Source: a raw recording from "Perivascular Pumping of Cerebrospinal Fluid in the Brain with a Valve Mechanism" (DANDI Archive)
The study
The authors imaged penetrating branches of the middle cerebral artery in living mice by two-photon microscopy, at depths of 0 and 100 µm, while air puffs stimulated the whiskers. They ask how arterial wall motion could affect cerebrospinal fluid in the spaces around these vessels.

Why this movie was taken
It is one of many recordings made to follow vessel size around a sensory stimulus; it was not chosen for what it shows and may be uneventful. The animal is a female C57BL/6JRj mouse, 87 days old, imaged at 0 µm, the upper plane. The single grayscale panel shows FITC dye in the blood (910 nm excitation): lumens are bright, so their width reports vessel diameter. The round profile near the centre is the penetrating artery in cross-section; other vessels lie around it. Baseline is 0 to 30 s, air puffs 30 to 60 s, no stimulus 60 to 89 s (protocol timing). Each of 178 frames averages 57 raw frames (about 0.5 s), so heartbeat pulsation is not resolved. Vessel walls and the surrounding fluid are not labelled. No scale is recorded; contrast is fixed, and motion and bleaching are uncorrected. Any comb-like edges are a scan artefact.

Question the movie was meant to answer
Does the artery's diameter change around whisker stimulation, and if so, when and how?

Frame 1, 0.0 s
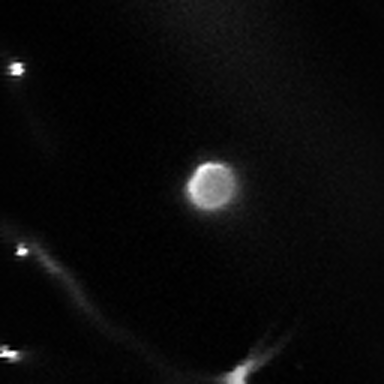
The penetrating artery carries blood from the middle cerebral artery's surface branches down into the cortex, and here it is cut across just as it begins that descent. Its wall, unlabelled and lost in the dark surround, should hold an endothelial lining wrapped by rings of smooth muscle. Those rings normally keep the vessel partly constricted, so relaxing them widens the lumen and contracting them narrows it. In other work, whisker input makes active neurons, with interneurons, astrocytes and endothelium contributing, release signals that relax this muscle within seconds; arousal and spontaneous vasomotion also change its tone. The air puffs from 30 s will test whether this artery responds, and any wall movement could displace fluid around it.

For now the artery is at baseline, open and perfused: FITC-plasma fills a nearly round lumen. The dye forms a bright crescent along roughly half of the margin, up to nearly twice as bright as the core, while the opposite edge has no bright rim and fades more gradually. Red cells exclude dye, so a plasma-rich layer could lie on one side if they flow off-centre; a tilted vessel would also give one sharp, bright edge and one blurred edge. Thinner, fainter vessels nearby also carry dye. One frame gives a reference diameter but cannot show whether tone is steady or already drifting.

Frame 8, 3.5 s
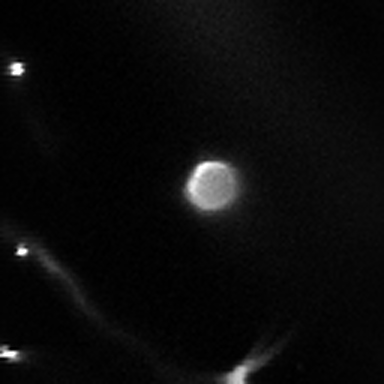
The artery seems to be dilating slightly on its own, well before any air puff. Its FITC-filled lumen is a few percent wider than at the start, with most of the gain in the last second or so, and its edge has moved outward on several sides while the neighbouring vessels stayed in place. That pattern fits a real widening better than a sideways shift of the brain. A small change in focal depth through a tilted vessel could still mimic part of it.

If it is real, the smooth muscle rings have probably relaxed a little. Spontaneous vasomotion, in which muscle calcium and tone rise and fall over several seconds, could do this, as could a brief change in arousal or movement; neither is recorded here. The baseline may therefore not be flat, so a response to the puffs will have to stand out from such drifts. The plasma-bright margin persists, brightest on the same side.

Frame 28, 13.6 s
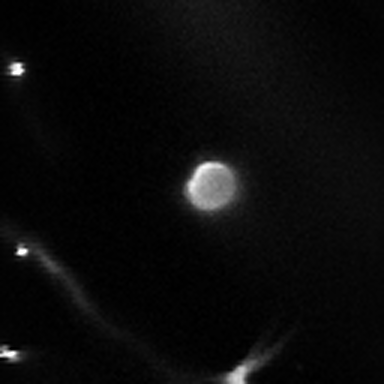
The artery's spontaneous dilation grows a little further and then fades. Its FITC-filled lumen keeps widening until about 5 s, reaching roughly 8% above its width at 2.5 s, then narrows quickly for three seconds and more slowly after that, ending about 2% smaller than at 3.5 s and still 2% larger than at the start. The change is similar along both axes. The smooth muscle rings have probably relaxed for two to three seconds and then regained most of their tone, a self-limited rise that came with no whisker stimulus. This sets a scale for the test: a brief rise of up to 8% can occur without puffs.

As the wall draws back, mainly at the upper shoulders, a small dye-filled bump on the plasma-bright side becomes more distinct. The bump may be the mouth of a side branch or part of the tilted artery just out of plane, made clearer as the wall beside it retreats. The neighbouring vessels stay in place, so a large sideways brain movement is unlikely.

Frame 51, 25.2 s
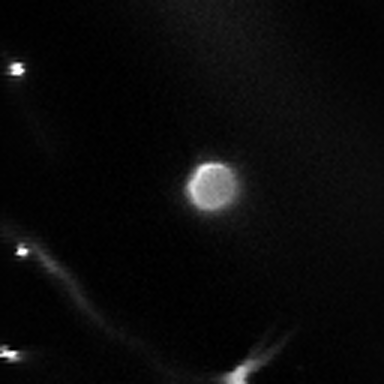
The artery makes one more small, self-limited dilation during baseline and returns to its resting calibre. Its FITC-filled lumen is steady until about 19 s, widens by about 3% to a peak near 21.5 s, and is back by 24 to 25 s, ending within about 1% of its 13.6 s width along both axes. The smooth muscle rings are probably wandering slightly around a set level of tone, as in spontaneous vasomotion or a brief change in arousal. Two baseline rises of unequal size, about 16 s apart, are too few to show a rhythm. The late-baseline calibre still gives a usable reference for the air puffs, because it is steady to within about 1% from one moment to the next.

The outline is a little more angular: the wall on the plasma-bright side looks flatter, and the small bump now blends into a corner of the lumen. Slightly uneven muscle tone around the wall could do this, as could a small focus shift through a tilted vessel. The blending makes a separate side-branch mouth less certain than I suggested earlier. The neighbouring vessels keep their positions, so the tissue as a whole has not moved appreciably sideways.

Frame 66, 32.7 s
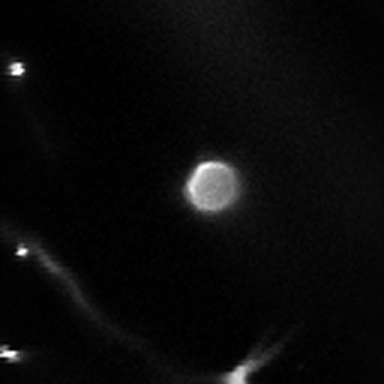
The artery begins to dilate about two seconds after the air puffs start. Its FITC-filled lumen narrows by about 1% through the end of baseline, holds for the first second of puffs, then widens by roughly 6% between about 31 and 33 s. The margin moves outward by a similar amount on every side while neighbouring vessels stay in place, which favours real widening over sideways brain movement or a slide along a tilted vessel.

The smooth muscle rings have probably relaxed. A delay of one to three seconds fits neurovascular coupling, in which active neurons and their partners lower muscle calcium and tone; startle or arousal from the puff could contribute. This change is no larger than the spontaneous widening that peaked near 5 s, however, so timing alone does not prove it is evoked. Continued growth would strengthen that reading.

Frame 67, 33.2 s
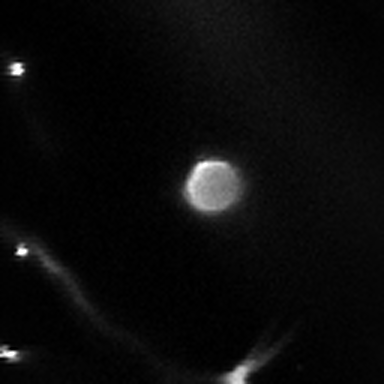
The artery keeps dilating, and fast, about three seconds into the air puffs. In half a second its FITC-filled lumen widens by another 4%, nearly equally along both axes, and is now about 10% wider than just before the puffs. The wall moves outward all the way round, somewhat more on the upper and dimmer sides than on the lower side, while the neighbouring vessels stay almost in place, so a whole-tissue shift does not explain it.

The smooth muscle rings are probably still relaxing all around the vessel. The total now exceeds the largest spontaneous rise of the baseline, about 8%, and it is still growing, which strengthens the case for an evoked response, though arousal could still contribute. An even widening is what loss of ring tone should give: blood pressure then pushes the whole circumference outward. Outward wall motion would press on any fluid beside it, but that fluid is unlabelled.

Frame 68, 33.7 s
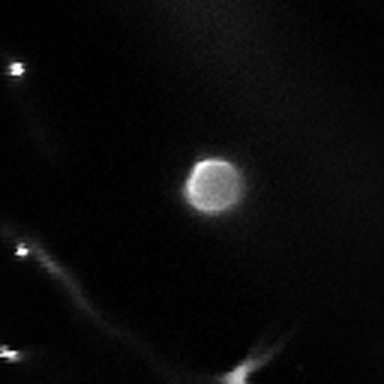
The artery is still dilating at almost the same rate, nearly four seconds into the puffs. Its FITC-filled lumen gains about another 4%, along both axes, and is now roughly 14% wider than just before stimulation. In this half second the upper, lower and dimmer sides move most and the plasma-bright side least, so the outline becomes slightly rounder.

The smooth muscle rings are probably continuing to relax, with different parts of the wall yielding at slightly different moments. A third successive gain takes the artery well beyond anything it did during baseline, which favours a response to the puffs over a chance fluctuation. Startle or movement at puff onset remains possible, since neither is recorded.

The neighbouring vessels keep their positions, but the fine branches of one look more blurred, so a small focus or tissue movement may accompany this step.

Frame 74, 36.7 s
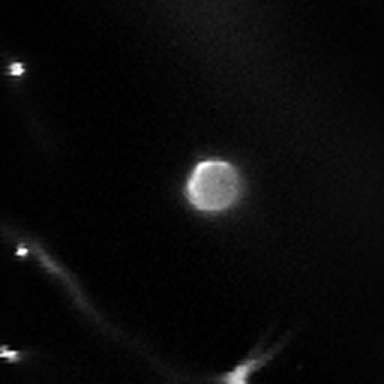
The artery reaches its peak and begins to give back part of its gain, although the air puffs continue. Its FITC-filled lumen tops out near 34 to 35 s, about 15% wider than just before the puffs, or roughly a third more cross-sectional area. It then narrows along both axes to about 4% below its 33.7 s width, still some 9% above the pre-puff calibre. The wall draws inward on every side, and the outline again becomes flat-sided.

The smooth muscle rings have probably regained some tone. An early peak is the expected shape: in awake mice, penetrating arterioles peaked within the first 5 s of whisker air puffs (PMC9780254). A brief arousal response to puff onset could look similar. A baseline-like fluctuation is less likely, because this rise is nearly twice the largest one seen before the puffs.

The neighbouring vessels stay in place, but one vessel's fine branches look sharper again, so a focus shift may contribute slightly to the narrowing.

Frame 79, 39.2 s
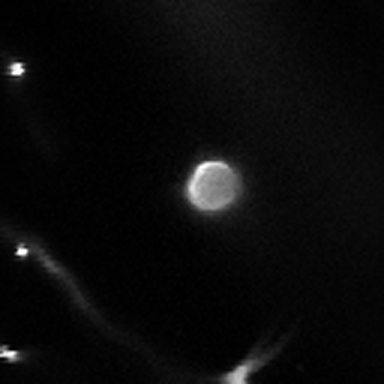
The artery keeps narrowing while the puffs continue. Its FITC-filled lumen loses about another 3 to 4%, along both axes, and ends roughly 5 to 6% wider than just before stimulation. Half of the early dilation is lost by about 38 s, some four seconds after the peak, whereas it took only about two seconds to develop. The smooth muscle rings are probably regaining tone gradually, more slowly than they lost it. A fading initial response to the puffs would fit, but so would the end of a brief arousal response.

The wall draws in most at the upper side and the side opposite the plasma-bright margin, the parts that had moved out furthest, and the outline becomes rounder as some corners retreat. The dimmer edge stays blurred, as it has throughout, so small changes there are less certain. The neighbouring vessels stay in place.

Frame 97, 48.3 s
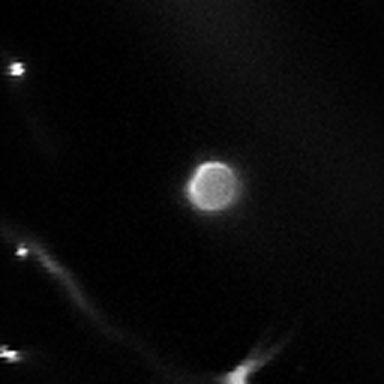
The artery settles onto a low shelf through the middle of the puff period and then drifts down from it, with no second dilation yet. Its FITC-filled lumen falls to about 51.3 on the scale where pre-puff calibre is 49.5, that is 3 to 4% above it, by 41 s, holds there until about 47 s, and ends about 2 to 3% above it. The loss is similar along both axes.

The smooth muscle rings have probably regained most of their tone although the whiskers are still being stimulated. A small residual dilation after an early peak would fit a response that adapts as the neural drive weakens. The shelf is no wider than the artery has been at moments in baseline, however, so this trial alone does not establish a sustained plateau.

The plasma-bright side is flat again, as it usually is when the artery is less dilated, and the small bump stands out more clearly. Neighbouring vessels stay in place.

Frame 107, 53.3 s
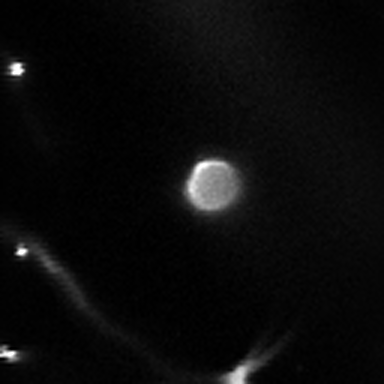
The artery first completes its return and then starts to dilate again, about 22 seconds into the puffs. Its FITC-filled lumen keeps narrowing until about 52 s, when it is back at its pre-puff calibre. It then widens by about 7% along both axes in roughly a second and a half. The upper wall and the shoulder on the plasma-bright side lead, while the lower wall has so far moved little. Neighbouring vessels keep nearly the same positions and sharpness, so real widening is likelier than tissue movement.

The smooth muscle rings have probably relaxed again. A late second phase is a known possibility: in awake mice given 30 s of whisker air puffs, arteriole smooth muscle calcium fell twice, near 2.5 s and again between 20 and 30 s, and astrocytes amplified the later dilation (PMC9780254). A movement or arousal episode, or spontaneous vasomotion, could also begin this abruptly, and one trial cannot tell them apart.

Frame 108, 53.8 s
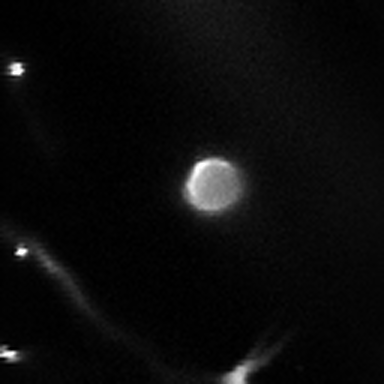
The artery keeps dilating, and over this half second it widens by about 5% along both axes. The wall now moves outward on every side: the upper wall, flat a moment ago, bows out, the side opposite the plasma-bright margin moves furthest, and the lower wall, which had lagged, joins in.

The smooth muscle rings are probably still relaxing, so blood pressure pushes the flattened wall into a rounder shape. The lumen is now about 13% wider than at its low point near 52 s, close to the size of the early dilation, and it has got there as quickly. A late phase of the response to sustained puffs, a movement or arousal episode, or vasomotion could each relax the muscle this way; the stimulus has not changed, so the trigger is not visible.

Neighbouring vessels keep their positions, but one vessel's fine branches look slightly softer, as at 33.7 s, so a small focus shift may accompany the widening.

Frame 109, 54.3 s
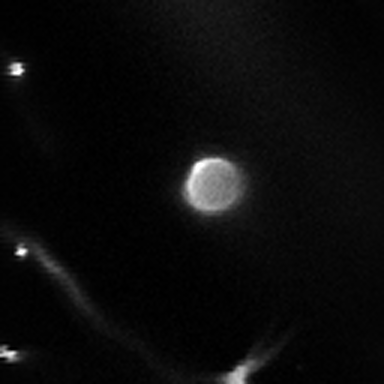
The artery's second dilation is slowing but has not stopped. Its FITC-filled lumen gains about 2 to 3% along both axes, half the gain of the previous step, and is now roughly 16% wider than at its low point near 52 s. The wall moves outward by a similar small amount on every side. The smooth muscle rings are probably still relaxing, with the fast phase lasting about two seconds, much like the early rise after puff onset.

The corner on the plasma-bright side smooths into a curve while the shoulder above it brightens. Falling tone would let pressure round the wall this way. One neighbour's fine branches soften a little further, so a small focus shift may accompany the dilation. A slide through a tilted vessel, however, should carry the outline sideways rather than widen it on all sides. Neighbouring vessels stay in place.

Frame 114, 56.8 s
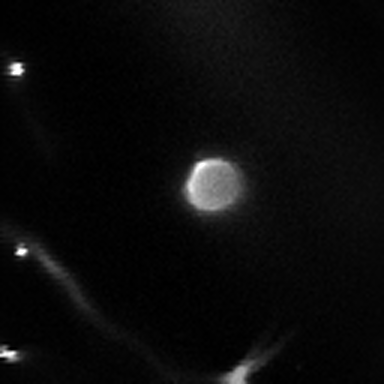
The artery's second dilation has peaked, and the vessel is regaining tone while the puffs are still on. Its FITC-filled lumen tops out near 55 s, about 17% wider than its pre-puff calibre and slightly beyond the early peak, then falls by about 4% over the next second and a half. From 54.3 s to now the net loss is about 4% from upper to lower wall and 2 to 3% from side to side. The wall draws in on every side, and the lumen is still some 12% wider than before stimulation.

The smooth muscle rings have probably stopped relaxing and begun to contract, since the plasma-bright side flattens and the outline becomes angular again, as it did when the early dilation faded. A rise, a brief peak and a prompt retreat within a few seconds match the shape of the early dilation, so both may come from brief bursts of dilating drive, whether sensory or from arousal or movement.

The neighbouring vessels stay in place.

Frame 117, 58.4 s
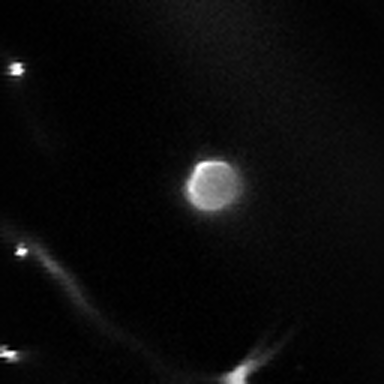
The artery keeps narrowing, before the air puffs are due to end. Its FITC-filled lumen loses another 3 to 4% along both axes. The upper wall and the side opposite the plasma-bright margin, which bowed out furthest, draw in most, while the lower and plasma-bright sides retreat less. The lumen is still about 8% wider than before the puffs, so the second dilation is fading rather than finished.

The smooth muscle rings are probably regaining tone, gradually as before. Because the retreat began near 55 s, during stimulation, loss of whisker input cannot have started it; adaptation of a late response, or a fading arousal or movement episode, fits better. The uneven return suggests that the upper and dimmer sides of the wall yield more readily than the others, although a focus shift through a tilted vessel could exaggerate this. Neighbouring vessels keep their positions, so sideways tissue movement is unlikely.

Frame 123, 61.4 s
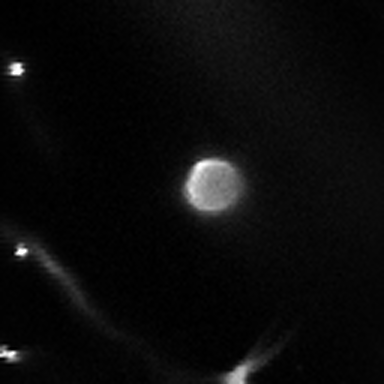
The artery starts a third dilation just after the air puffs are due to end, before the second has fully faded. Its FITC-filled lumen narrows slightly further until about 60 s, still some 6% wider than before stimulation, then widens by about 6% in little over a second, ending some 13% above the pre-puff calibre. Both axes widen and the wall moves outward on every side, the upper wall most.

The smooth muscle rings have probably relaxed once more. Ending whisker input should by itself reduce any dilating drive, so this is not a simple loss-of-stimulus effect. In awake mice, whisker air puffs prompted running at both onset and offset of stimulation (PMC9780254), so the animal may have stirred as the puffs stopped. The rise begins within about a second of the protocol's end, sooner than the first followed puff onset, so its trigger could also have come slightly earlier, or coincide by chance. The gaps between rises, about 20 s and then 8 s, do not suggest a regular rhythm.

Neighbouring vessels keep their positions, but one vessel's fine branches look slightly softer, so a focus shift may add a little to the gain.

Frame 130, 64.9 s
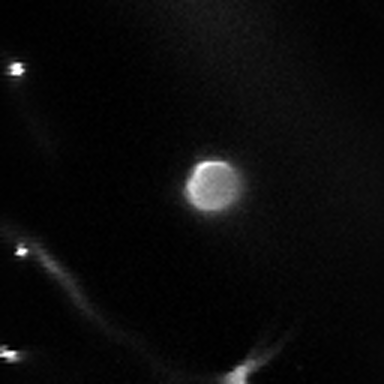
The artery's third dilation peaks and is already reversing. Its FITC-filled lumen widens a little further to a peak near 62 s, about 14% above the pre-puff calibre, then loses about 6% by 64.9 s, ending close to its width before this rise but still some 7 to 8% wider than before stimulation. Both axes narrow, and the wall draws in all the way round, the upper side most.

The smooth muscle rings have probably regained tone. The retreat follows the puffs' end, but the second dilation faded similarly during stimulation, so stimulus withdrawal need not be the cause. The three large rises share a fast onset and a slower fall, which suggests similar brief episodes of relaxation, whatever triggers each one.

Neighbouring vessels stay in place, and the fine branches do not clearly sharpen, so refocusing does not readily explain this retreat.

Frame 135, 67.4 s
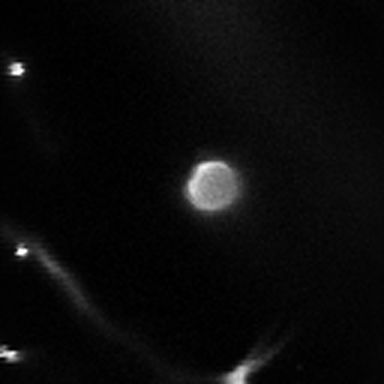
The artery goes on narrowing, more slowly, about seven seconds after the puffs were due to end. Its FITC-filled lumen loses 1 to 2% along both axes and is still about 6% wider than before stimulation, so the third dilation is not over. The smooth muscle rings are probably still regaining tone, with no sign so far of constriction below baseline after stimulation.

The small bump on the plasma-bright side begins to stand out again as the wall above it sits slightly further in, as at 13.6 s. Its return as the lumen narrows suggests a lasting feature, such as a branch mouth or tilted wall, rather than a passing contraction. One neighbour's fine branches look more clearly separated, so a small focus change may accompany this retreat.

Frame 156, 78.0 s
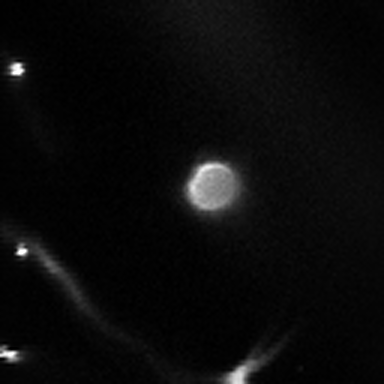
The artery finishes its slow return, with no fourth rise. Its FITC-filled lumen keeps narrowing until about 70 to 71 s, holds steady for some six seconds at 2 to 3% above its pre-puff calibre, then slips slightly, ending about 4% smaller than at 67.4 s along both axes. The third dilation has therefore taken about nine seconds to fade after its peak, much longer than the two seconds it took to develop. The smooth muscle rings have probably recovered nearly all of their resting tone. There is no constriction below baseline after stimulation, because the lumen stays at or above its late-baseline width.

The upper wall, the shoulder above the bump and the dimmer side draw in most, the parts that bowed out furthest during the rises. The bump persists, which supports a lasting anatomical feature. The absence of another rise argues against a regular 8 s vasomotion rhythm.

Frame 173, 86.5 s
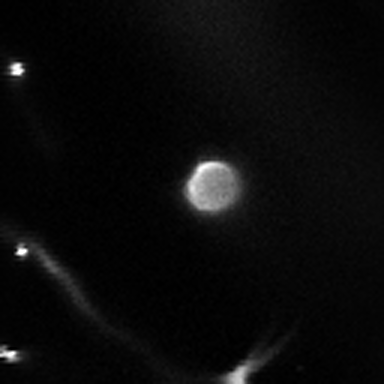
The artery stays quiet until about 85 s, close to its pre-puff calibre, then makes a small fourth dilation, some 25 s after the puffs were due to end. Its FITC-filled lumen widens by about 5% in the last second and a half, along both axes and on every side, with the plasma-bright side moving slightly more than the rest.

The smooth muscle rings have probably relaxed a little. No whisker stimulus is being given, so spontaneous vasomotion or a brief arousal or movement episode is the likelier cause. The rise is about a third the size of the three large ones and similar to the baseline fluctuations near 5 and 21 s. It therefore shows what this artery does without puffs, and the large rises stand well above that, although the third of them also began as the puffs ended. Its timing fits irregular rather than rhythmic changes in tone.

Neighbouring vessels stay in place and their sharpness does not clearly change, so tissue movement is an unlikely cause.

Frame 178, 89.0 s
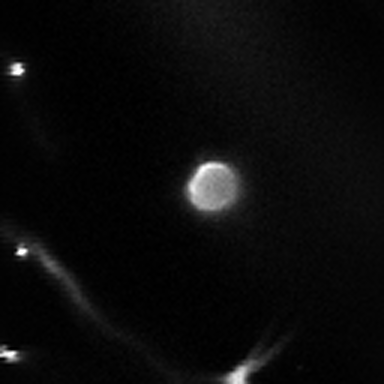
The artery loses its small fourth dilation steadily as the recording ends. Its FITC-filled lumen falls by about 3% from its 86.5 s width, along both axes, and finishes 3% above its pre-puff calibre. The smooth muscle rings are probably regaining tone, since the plasma-bright side flattens and the outline turns angular again, as when earlier rises faded. The neighbouring vessels stay in place, but one vessel's fine branches separate more clearly, so a slight focus change may accompany this.

Over the whole movie, the artery makes three large dilations, peaking about 15, 17 and 14% above its pre-puff calibre near 34, 55 and 62 s, and smaller unstimulated ones of 3 to 8%. Each rises within two to four seconds and fades more slowly. The first starts about two seconds after puff onset, the second late in the puffs and the third as they end. The size and timing of the first favour a response to puff onset. A single trial cannot separate touch from startle or movement, nor show what triggered the later two; repeated trials with movement tracked would be needed.

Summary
A penetrating artery delivers blood from the cortical surface into the brain. Its calibre is set by smooth muscle rings, which are unlabelled here; dye-filled plasma reports only the lumen. In other work, neuronal activity, arousal and spontaneous vasomotion all relax this muscle within seconds.

The artery stayed open and perfused. During baseline it widened by about 8% to a peak near 5 s and by about 3% near 21 s, returning each time. It began to dilate about two seconds after puff onset, peaked near 34–35 s about 15% above its pre-puff calibre, lost half of that by 38 s, held a shelf of 3–4% from 41 to 47 s and was back by 52 s. A second dilation then peaked near 55 s at about 17% and was fading, but still about 6%, when a third began near 60.5 s. That one peaked near 62 s at about 14% and took until about 70 s to fade. A small fourth rise of about 5% came at 85–86.5 s. Muscle relaxation and recovery probably drove these changes. The wall moved outward on every side in each large rise, neighbouring vessels shifted by far less than the wall moved, and one neighbour kept its width during the first. Slight blurring of fine branches in the large rises suggests some focus change, but too little to explain them.

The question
Yes, the diameter changes, equally along both axes. Compared with 0.0 s, the lumen is about 11, 8 and 14% wider at 33.2, 53.3 and 61.4 s, and about 4% wider at 89.0 s. The first rise is probably evoked: it follows puff onset by about two seconds and is nearly twice the largest baseline rise. In four other recordings of the same protocol, two from this mouse and two from another, the artery also widened from about 33–34 s and peaked near 35 s, by 10–12% in this mouse and 2–8% in the other, where it was no clearer than baseline changes in size. Touch and startle cannot be separated, because there is no unstimulated trial or movement record. The second rise also appears in all four, but at variable times (peaks near 43, 48, 52 and 53 s), so it is tied to the puff period rather than to a fixed delay. In awake mice, 30 s of puffs gave an early and a late dilation, and puffs prompted running at onset and offset (PMC9780254); either could account for the second rise, and the latter for the third. There is no large sustained plateau in this trial and no constriction below baseline.

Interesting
1. The wall moves unevenly. At each large peak the upper wall and the wall opposite the plasma-bright side move out by nearly a fifth of the vessel's radius, and the lower and plasma-bright walls by roughly half to two-thirds as much (30 versus 55 s). Local tethering or uneven muscle could cause this, and would make fluid displacement uneven. Confidence is moderate, because tilt could mimic it. Z-stacks with wall and fluid labels would test it.

2. Dilation is faster than recovery: each large rise takes two to three seconds and its fall several more. Muscle may lose tone quickly and regain it slowly, so the wall would push fluid faster than it draws it back. Confidence is high for the shape and low for its effect on fluid. Muscle calcium imaging and labelled fluid would test it.

3. All five recordings begin with a lumen about 3% narrower than later in baseline, so part of the early widening may follow the start of imaging, for example as the animal reacts to the scanner. Confidence is low. Discarding the first seconds, or imaging longer before the puffs, would test it.

4. The plasma-bright margin stays on the same side at every calibre. Red cells may flow off-centre, perhaps because of an upstream bend or branch, giving uneven shear on the endothelium. Confidence is low, since the opposite edge is also more blurred, as a tilted wall would make it. Labelled red cells and fast line scans would test it.

